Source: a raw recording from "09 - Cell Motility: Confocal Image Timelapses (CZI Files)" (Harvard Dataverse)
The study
Live cells with a constitutive red fluorescent reporter were imaged hourly in hydrogels (3D culture inferred) under three conditions: Control, Stiff and CondMed (inferred: untreated, stiffened gel, conditioned medium). Each has three gels and three fields per gel, in four sessions. Species, cell type and gel composition are not stated.

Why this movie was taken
It is one of many recordings made for cell tracking, not chosen for what it shows. This is Control, gel 1, field 3, last session: 10 frames, 1 h apart, labelled hours 65-74 (possibly up to 1 h earlier; hour 0 undefined). Both panels show one 639 µm field, 10x/0.30, 1.07 µm/pixel. Left: red reporter in grey, maximum projection of 27 planes (nominal step 5.67 µm). Right: the same signal in red over one middle brightfield plane, used by the authors to track gel drift. Drift is uncorrected: shared motion is gel or stage movement, and brightness can change as cells enter or leave the imaged depth. The projection hides depth; the brightest parts saturate. Lack of red does not mean lack of reporter. Large round brightfield outlines are unidentified.

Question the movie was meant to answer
Do the cells move or change shape within the control hydrogel over these hours, beyond any motion shared by the whole field?

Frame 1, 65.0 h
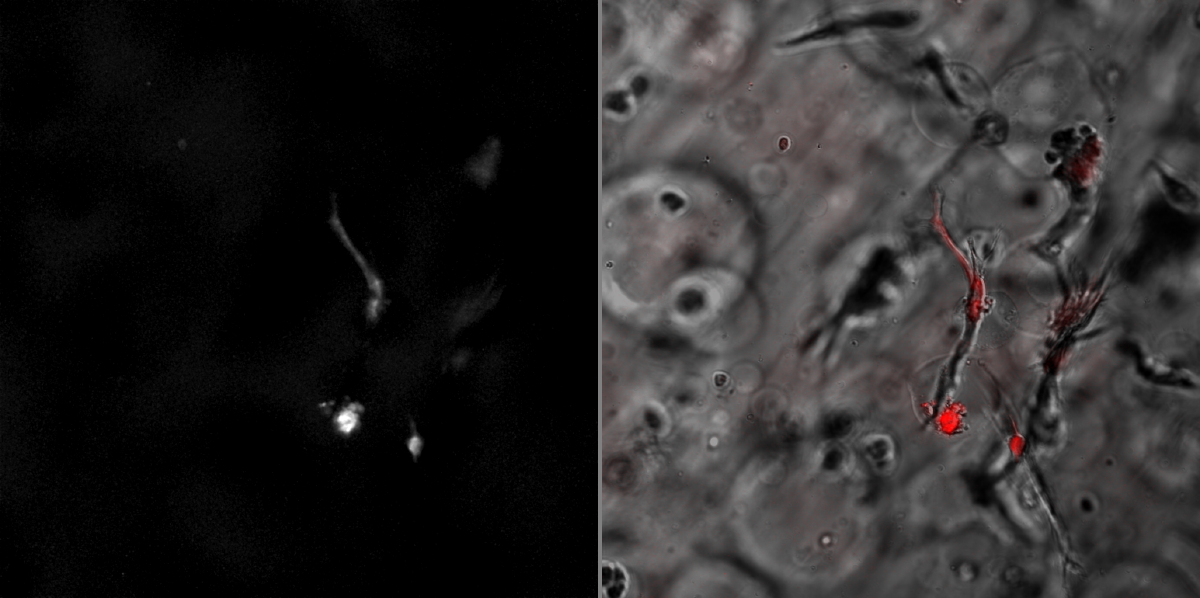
The system is a sparse population of living cells embedded in a soft hydrogel, carrying a constitutive red reporter that shows where cytoplasm lies rather than what signalling is active. In other 3D gels, elongated cells advance by pushing out actin-rich protrusions, gripping the matrix where it offers adhesion sites, and pulling the body forward with actomyosin. They squeeze through the mesh or degrade it as they go. Hourly imaging asks whether these untreated cells do this, beyond drift shared by the whole field.

By 65 h the cells have already taken on very different shapes. One reporter-positive cell is stretched roughly 140 µm, with a slender process reaching away from a thicker body, so it is probably anchored to the gel and polarised. A dark strand continues from that body to an intensely bright, compact, knobbly cell. The strand could be dimmer cells in a chain or a channel in the gel. The knobbly surface suggests blebbing, which could mean contractile motility, stress or death. A smaller cell nearby keeps a compact body with a fine process, while a weakly labelled neighbour bears a fan of spiky protrusions, suggesting exploration of the matrix. One frame cannot show which cells are moving.

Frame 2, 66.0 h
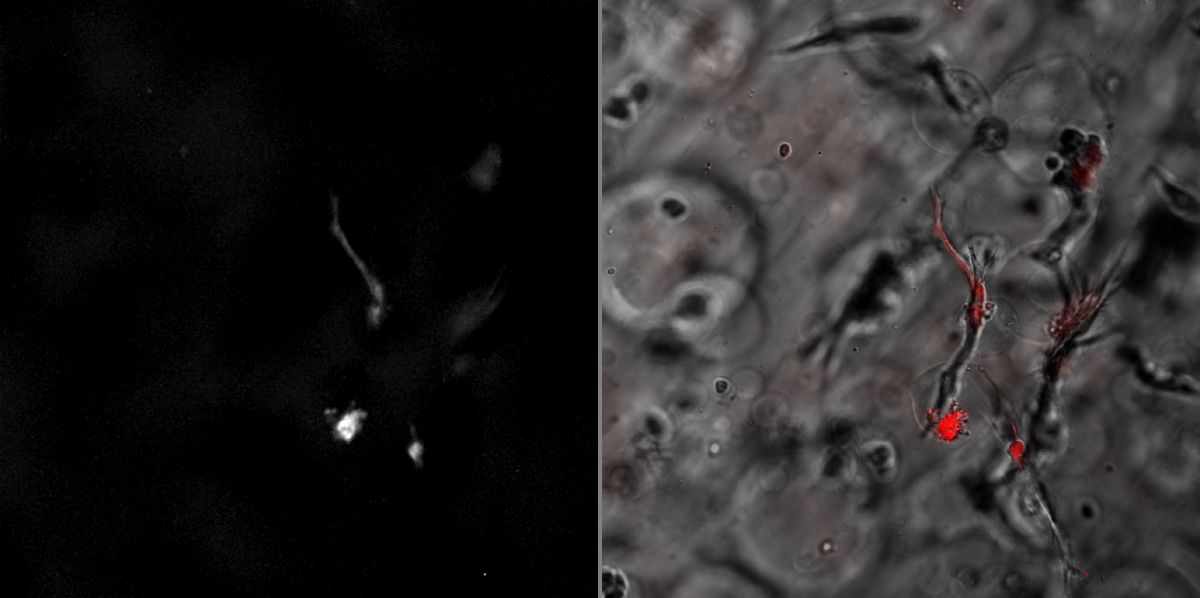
The gel carries almost everything along together this hour: fixed specks and most cells shift by roughly 7 µm in the same direction. Against that background the cells stay put but work at their edges. The elongated cell's body and the bend in its process ride with the gel, while its thin tip holds its place, so the process has lengthened by roughly 5-10 µm relative to the matrix. Brightfield shows the same thin end reaching farther, so reporter brightness alone does not explain it. At the fork beside it, the longer unlabelled branch shortens by about 15 µm. Slow actin-driven extension on one branch and withdrawal of another would explain this, though either could partly be a thin process crossing the single brightfield plane.

The intensely bright cell keeps its location but rearranges its lobes, becoming broader and more ragged. This shows an active or unstable surface, without separating blebbing motility from stress or dying. The spiky neighbour keeps its fan, and the small compact cell follows the drift, so neither shows clear travel. One interval cannot establish a migration direction.

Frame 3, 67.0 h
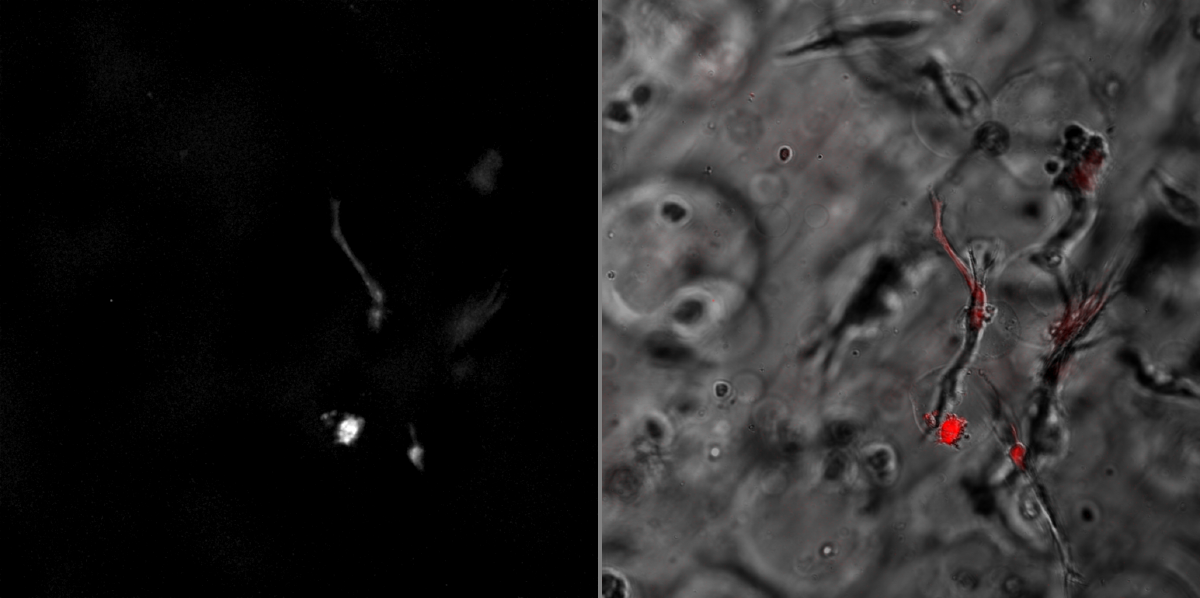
The cells still do not travel. The gel again shifts as a unit, about 4 µm, and the cell bodies, the spiky neighbour's fan and the small cell's process ride with it. What remains is local remodelling of cell edges.

The intensely bright cell changes most: it draws in the ragged lobes on the side facing the dark strand, by roughly 10 µm, and becomes a rounder, still studded mass. The small reporter-positive lobe beside it stays separate. Such reversal fits a contractile cortex pulling protrusions or blebs back in, but compaction with fragments alongside also fits a dying cell. Its persistent brightness argues against gross leakage of reporter, without proving health.

The elongated cell keeps last hour's gain. Its thin end stays as long or a few micrometres longer, and it divides into two short prongs that now hold more reporter. The extension has therefore lasted at least an hour and the tip is branching, as an actin-driven process might when it explores the matrix. The unchanged bend and body suggest a stable hold on the gel, or simple confinement.

Farther off, the dark strand below the spiky fan puts out a short, hooked process without visible reporter, about 20 µm long. An unlabelled cell in the strand is probably starting a protrusion.

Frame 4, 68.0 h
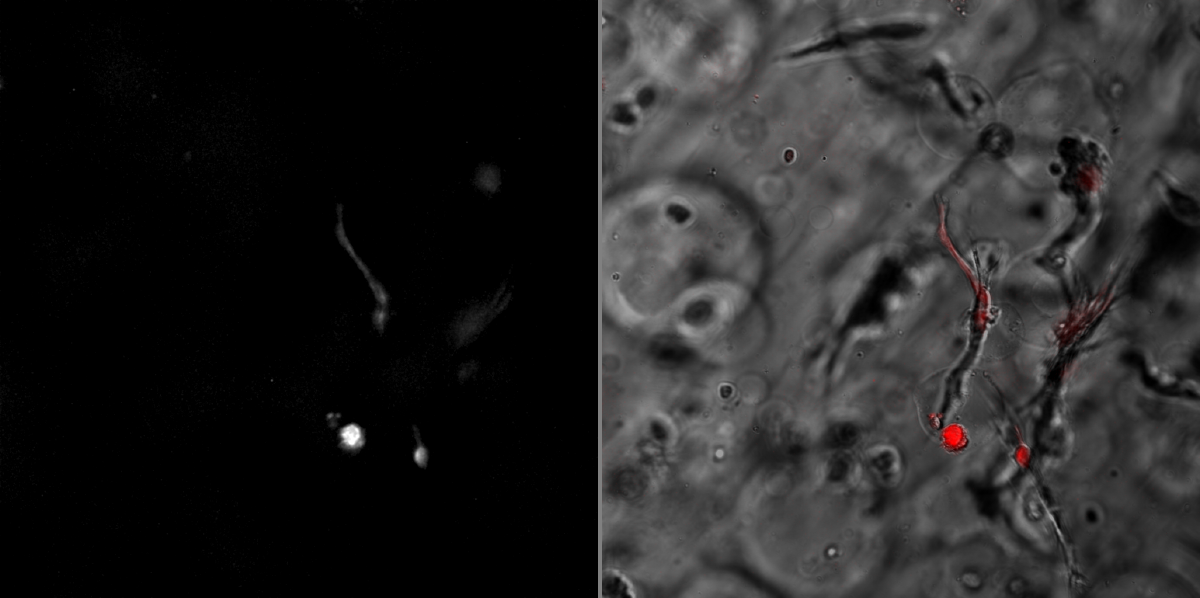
An unlabelled process grows out of the dark strand below the spiky fan this hour, roughly doubling to about 40 µm as it reaches toward the small cell's process. A cell with dim or absent reporter is probably protruding, which favours reading this strand as living cells rather than an empty channel.

The intensely bright cell finishes drawing in its ragged lobes and becomes a nearly smooth ball about 25-30 µm across, with only short knobs left on one rim. A contractile actomyosin cortex probably drives this rounding as grip on the gel is lost. It could precede division, follow stress or be an early stage of death, and no chromosome or death marker separates these. Its centre shifts only about 5 µm relative to the gel, much of which the lost lobes could explain, so this is not travel. The small lobe beside it simply rides the gel's 5 µm drift.

The faint reporter-positive cell in the dark cluster also compacts: its oblong signal shortens from about 50 to 30 µm, nearer the strand, while the cluster's dark lobes rearrange. This cell is blurred, so a change in depth could contribute.

The elongated cell's body and bend hold still in the gel, while its labelled tip falls back a few micrometres at most. The small cell begins to draw in the blunt tail opposite its process.

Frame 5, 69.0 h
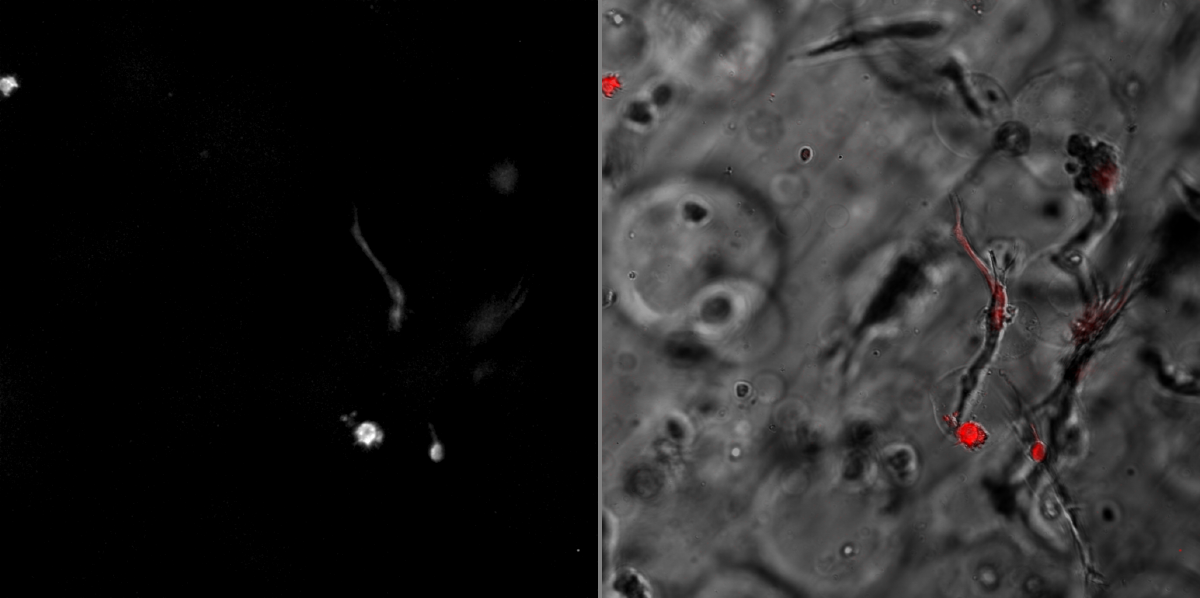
The unlabelled process from the dark strand reaches its greatest length so far, about 45 µm, and its tip now lies beside the small cell's fine process. The cell that makes it is probably probing the gel; contact with the small cell cannot be judged from one plane.

The intensely bright cell has not settled into a stable sphere: fresh, short projections now stud more of its rim and it is slightly broader. This weakens my earlier reading that rounding was finishing. Renewed surface activity fits a contractile cortex repeatedly releasing and retracting blebs, though a stressed or dying cell could look the same. No daughter cells have appeared. The two labelled patches of the small lobe beside it lie about 2 µm farther apart, too little to show fragmentation.

The small cell finishes withdrawing its blunt tail, and its body shifts about 3 µm toward its remaining process. This could be rear retraction, but so short a shift largely follows from losing the tail.

None of this is clear travel: the field moves about 17 µm, the largest shift so far, and all the cell bodies move with it. The elongated cell's forked tip closes to a single thin point and lags by only a few micrometres, too little to call retraction. A second bright, knobbly cell comes into view at the field's edge, carried in by the drift, so this rough, compact form is not unique to one cell.

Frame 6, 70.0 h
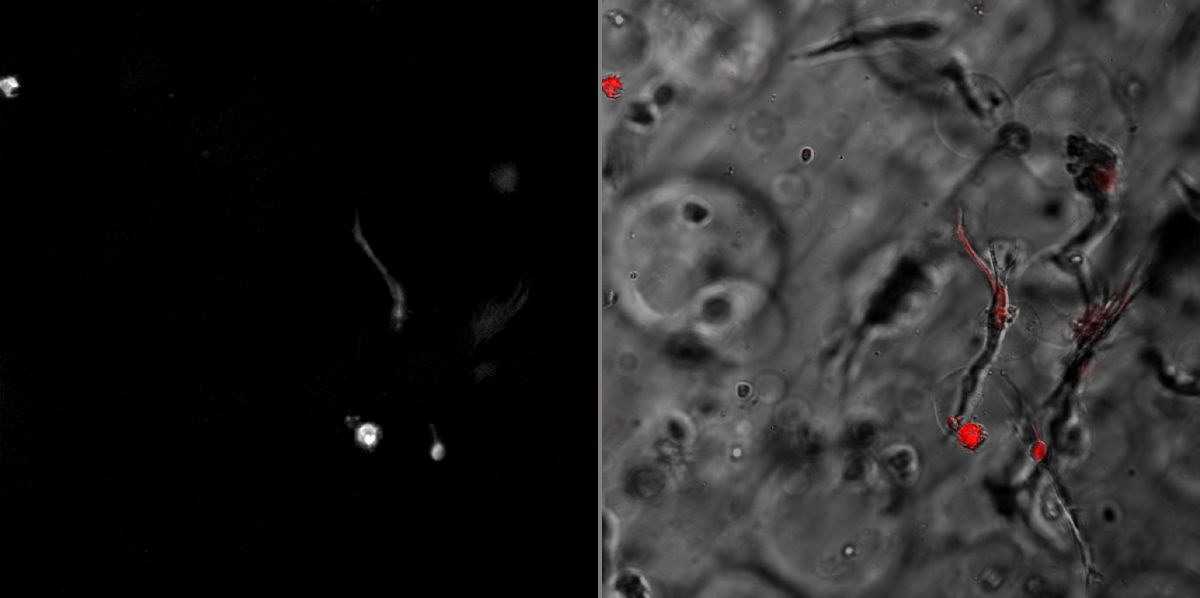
With the gel shifting only about 1 µm this hour, the cells' own activity stands out: they remodel their edges but do not travel. The unlabelled process from the dark strand pulls back, from about 45 to about 35 µm, and its tip leaves the small cell's process. Retraction from the tip while its base stays in place fits a protrusion that found no lasting hold.

At the forked end of the elongated cell, thin processes without visible reporter reach several micrometres farther and the fork becomes clearer, while the labelled tip beside them draws back by roughly 5-10 µm, in brightfield as well as reporter. The cell, or an unlabelled neighbour pressed against it, is probably probing with one actin-based protrusion as another shortens. Only one brightfield plane is shown, so a change of focus could add to this. The body and bend hold their place in the gel.

The intensely bright cell loses several projections from its lower rim and becomes rounder, though still studded. The small labelled patches beside it return to their earlier spacing, a change of about 2 µm, so the lobe is best read as stable. In the dark cluster, coarse round lobes give way to a finer, ragged edge. The small cell and the labelled spiky fan are essentially unchanged.

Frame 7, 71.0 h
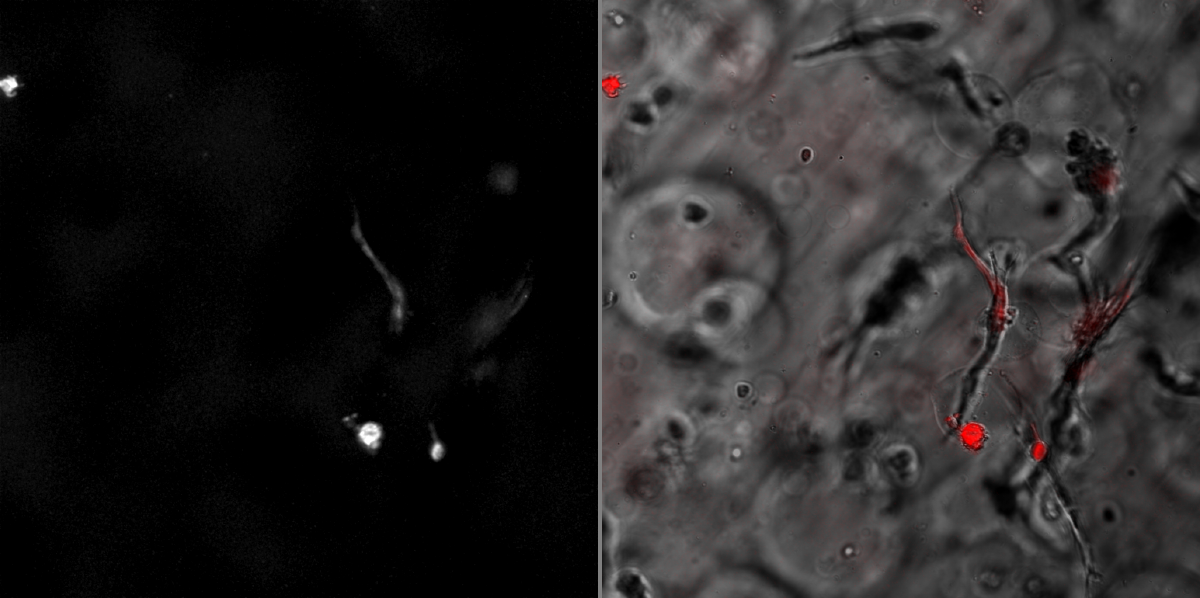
The elongated cell pushes its labelled process outward while the fork beside it draws in, so its edge activity shifts from one protrusion to another. With the gel almost still, the tip reaches roughly 15-20 µm farther along its existing line, the largest gain so far, while the body and bend hold their place. Actin-driven probing from an anchored body would explain this. Red background rises across the field, as it does in other gels recorded at this hour, so it is not a response of these cells, and the faint ends of the spiky fan and the small cell's process brighten with it. The elongated process, however, also lengthens in brightfield, so most of its gain is real and not just better visibility.

The unlabelled fork processes shorten into rounder lobes, making last hour's reach a brief probe or a focus effect. The process from the dark strand keeps retracting, to about 20 µm. The dark cluster regains coarse lobes, so its ragged edge did not last. The intensely bright cell stays studded and shifts at most a few micrometres, without division or clear travel.

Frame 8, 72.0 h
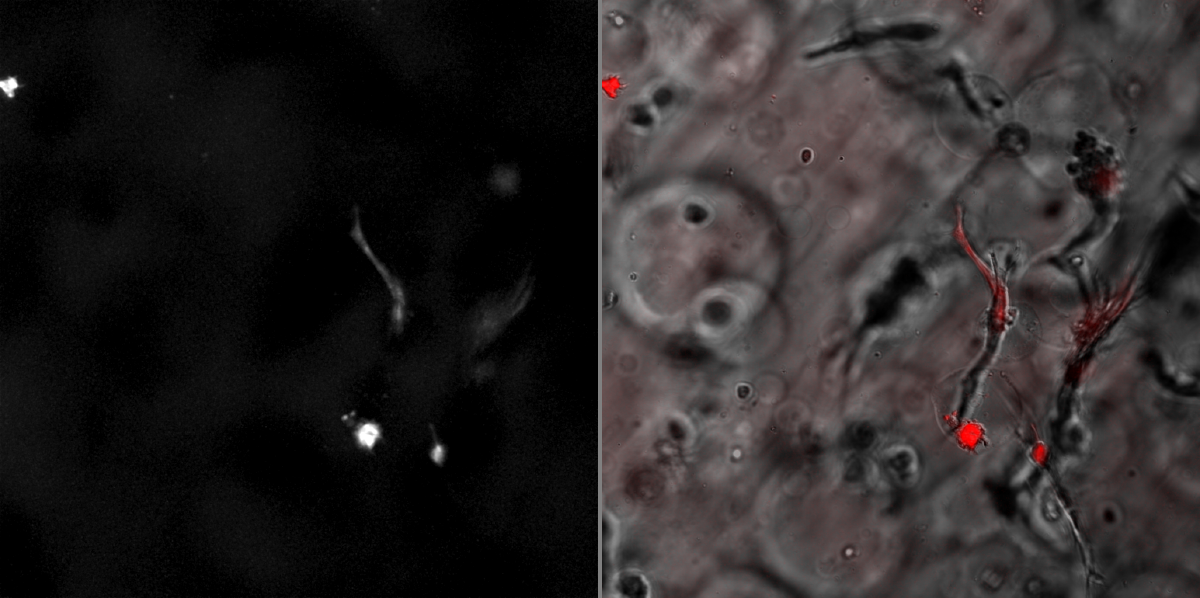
The elongated cell pulls its labelled process back, cancelling most of last hour's gain. The tip retreats roughly 15 µm along its own line and becomes blunter, in brightfield as well as reporter, while the body and bend hold still in a gel that moves about 1 µm. Red background rises again, which should make a faint tip easier to see, so dimming is a poor explanation. Probably the protrusion failed to grip the matrix and was drawn in by actomyosin, making the 71 h extension another probe rather than a step forward.

Two unlabelled processes behave similarly. The one from the dark strand completes its retraction and is lost against the strand's edge, ending a cycle that began at 67 h. A spindle-shaped cell farther off shortens its thin end by about 10 µm while its thick end stays put, so it contracts at one end without travelling.

The intensely bright cell grows more ragged again, with irregular projections around its rim, continuing its unstable surface activity. It neither divides nor clearly moves. The small cell starts to put out a short tail again and its body moves back about 3 µm, undoing its earlier shift. The spiky fan keeps its place.

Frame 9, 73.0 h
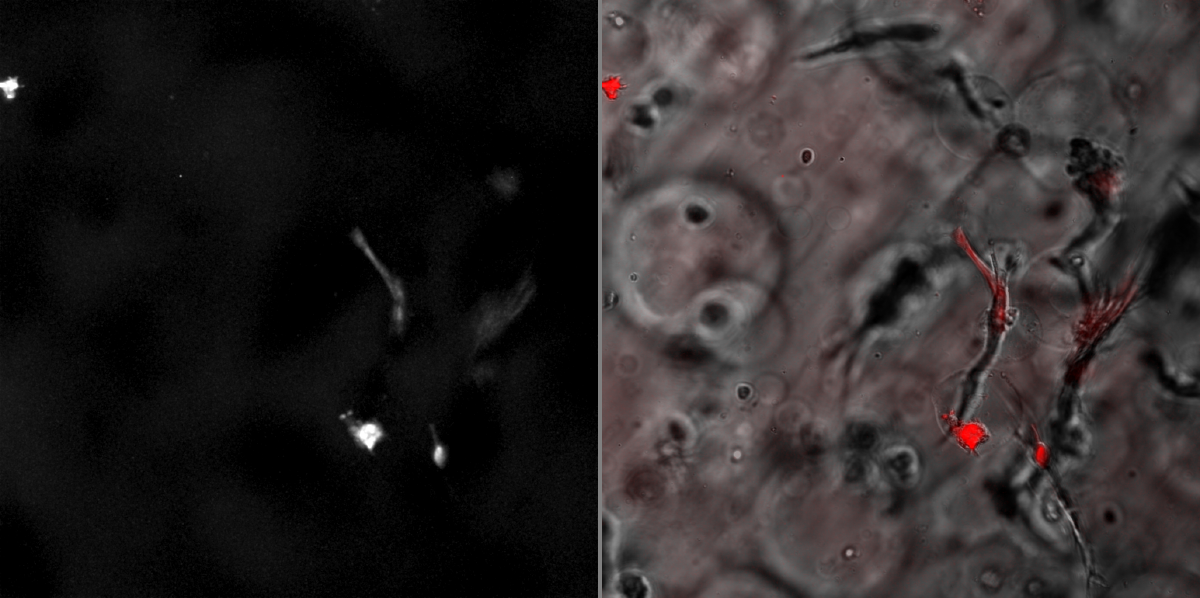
The elongated cell keeps retracting, now well past simply undoing its 71 h probe. With the gel nearly still and the body fixed, its labelled process loses the thin end segment, roughly 20 µm, and stops in a broader, blunt tip. Actomyosin probably draws in a protrusion that has lost its grip, and the swollen tip fits cytoplasm gathering there, although the thin end could partly have left the imaged depth. Beside it, one unlabelled fork process reaches up to about 10 µm farther, possibly a shift of protrusive activity between branches.

The intensely bright cell stays in place but becomes less round: it withdraws projections on the far side and extends toward the small labelled lobe, with signal now nearly bridging the gap. This strengthens the view that the lobe belongs to this cell or clings to it, but does not exclude stress or death.

The dark cluster's lobes rearrange without travel. The small cell and spiky fan hold position.

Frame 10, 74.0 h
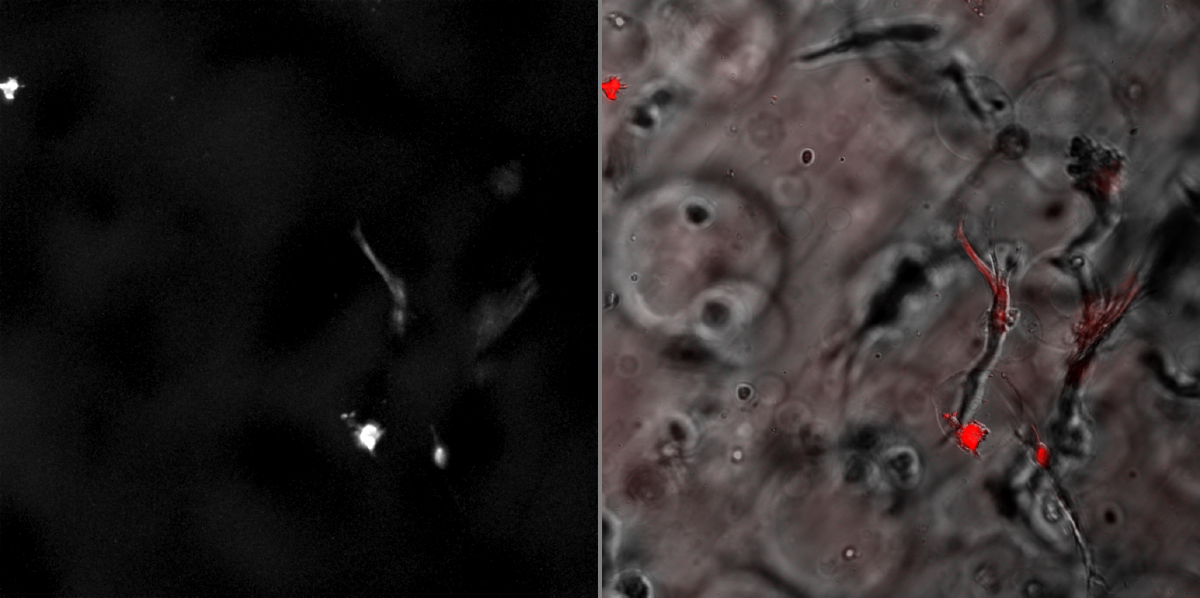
The elongated cell stops retracting and probes again. With the gel almost still and its body and bend fixed, a thin point regrows about 8-10 µm from last hour's blunt tip, so that retraction was not the start of a lasting withdrawal. At the fork beside it, one unlabelled process continues as a faint, beaded filament about 35 µm farther, and its rounded neighbour now bears a fine spike. Renewed actin-driven protrusion on several branches probably explains this, though thin processes entering focus could exaggerate the reach.

The intensely bright cell becomes blockier and draws in slightly on the side facing the small lobe, so last hour's near-bridge did not progress. Its cause, motility, stress or slow death, stays unresolved. The small cell and spiky fan hold position.

Over these nine hours, labelled and unlabelled control cells here repeatedly extend and withdraw processes, but none clearly travels beyond shared drift. They probably lack sustained grip, or the gel confines them.

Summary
Sparse cells in the control gel keep their places and spend these hours reshaping their edges. The reporter marks cytoplasm; it does not show actin, adhesion or force, so mechanisms here are inferred. From 65 to 69 h the whole field shifts together, most strongly at 69 h; from 70 h it is nearly still.

The elongated cell holds its body and bend fixed in the gel while its labelled process works. The process lengthens slightly at 66 h, keeps that length to about 68 h, shortens by 70 h, gains most at 71 h, retracts at 72-73 h and regrows a thin point at 74 h. It ends roughly 10-15 µm shorter than at 65 h. Brightfield follows the same course. An unlabelled process on the dark strand below the spiky fan appears at 67 h, reaches about 45 µm at 69 h and is gone by 72 h. In other cells such protrusion-retraction cycles probe the surroundings, with RhoA activity preceding retraction (PMC8942371). Actin-driven probing followed by actomyosin retraction, without lasting grip, probably explains both.

The intensely bright cell draws in ragged lobes by 68 h, sprouts projections again at 69 h and is ragged, then blocky, at 72-74 h. It neither divides nor travels. The small compact cell withdraws a tail by 69 h and regrows part of it from 72 h; the spiky fan holds position.

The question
The cells change shape, but none clearly moves beyond the shared motion. Between 65 and 74 h the field shifts by nearly 30 µm, and the followed cell bodies end within about 5 µm of where the gel alone would carry them. Shape change shows best in the bright cell at 65, 68, 69 and 74 h, in the strand's process at 67-72 h, and in the elongated cell's process at 71-74 h, when drift is small.

The movie answers partly. Shape change is clear for the bright cell and for these two processes. For the finest fork filaments, focus could exaggerate changes. The projection hides movement in depth, hourly frames miss quick excursions, and few cells are labelled, so the result cannot describe control cells generally.

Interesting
1. The two brightest cells share a compact, knobbly, unstable surface; the one at the field's edge is studded at 70 h and irregular by 74 h. They could be blebbing, stressed or slowly dying. I am confident of the shape changes, not of the cause. A membrane label imaged every minute with annexin V and a death dye, plus myosin inhibition, would help separate these.

2. The labelled process and neighbouring fork seem to trade activity: a fork branch shortens as the process lengthens at 66 h, the fork lengthens as the process shortens at 70 h, the reverse happens at 71 h, and one branch lengthens as the process retracts at 73 h. One cell's branches might compete for actin or tension. Confidence is low, because both advance at 74 h and the fork may belong to another cell. A membrane label with brightfield z-stacks could show this.

3. Labelled cells lie along dark strands that persist throughout. The strand below the fan grows and withdraws a 45 µm process, so it probably contains living cells with dim or absent reporter; the other strands could still be channels in the gel. Unlabelled cells may therefore be as active as labelled ones, and tracking the reporter alone would miss them. I am confident of the process, less so of which cell makes it. Nuclear, membrane and gel labels would tell.

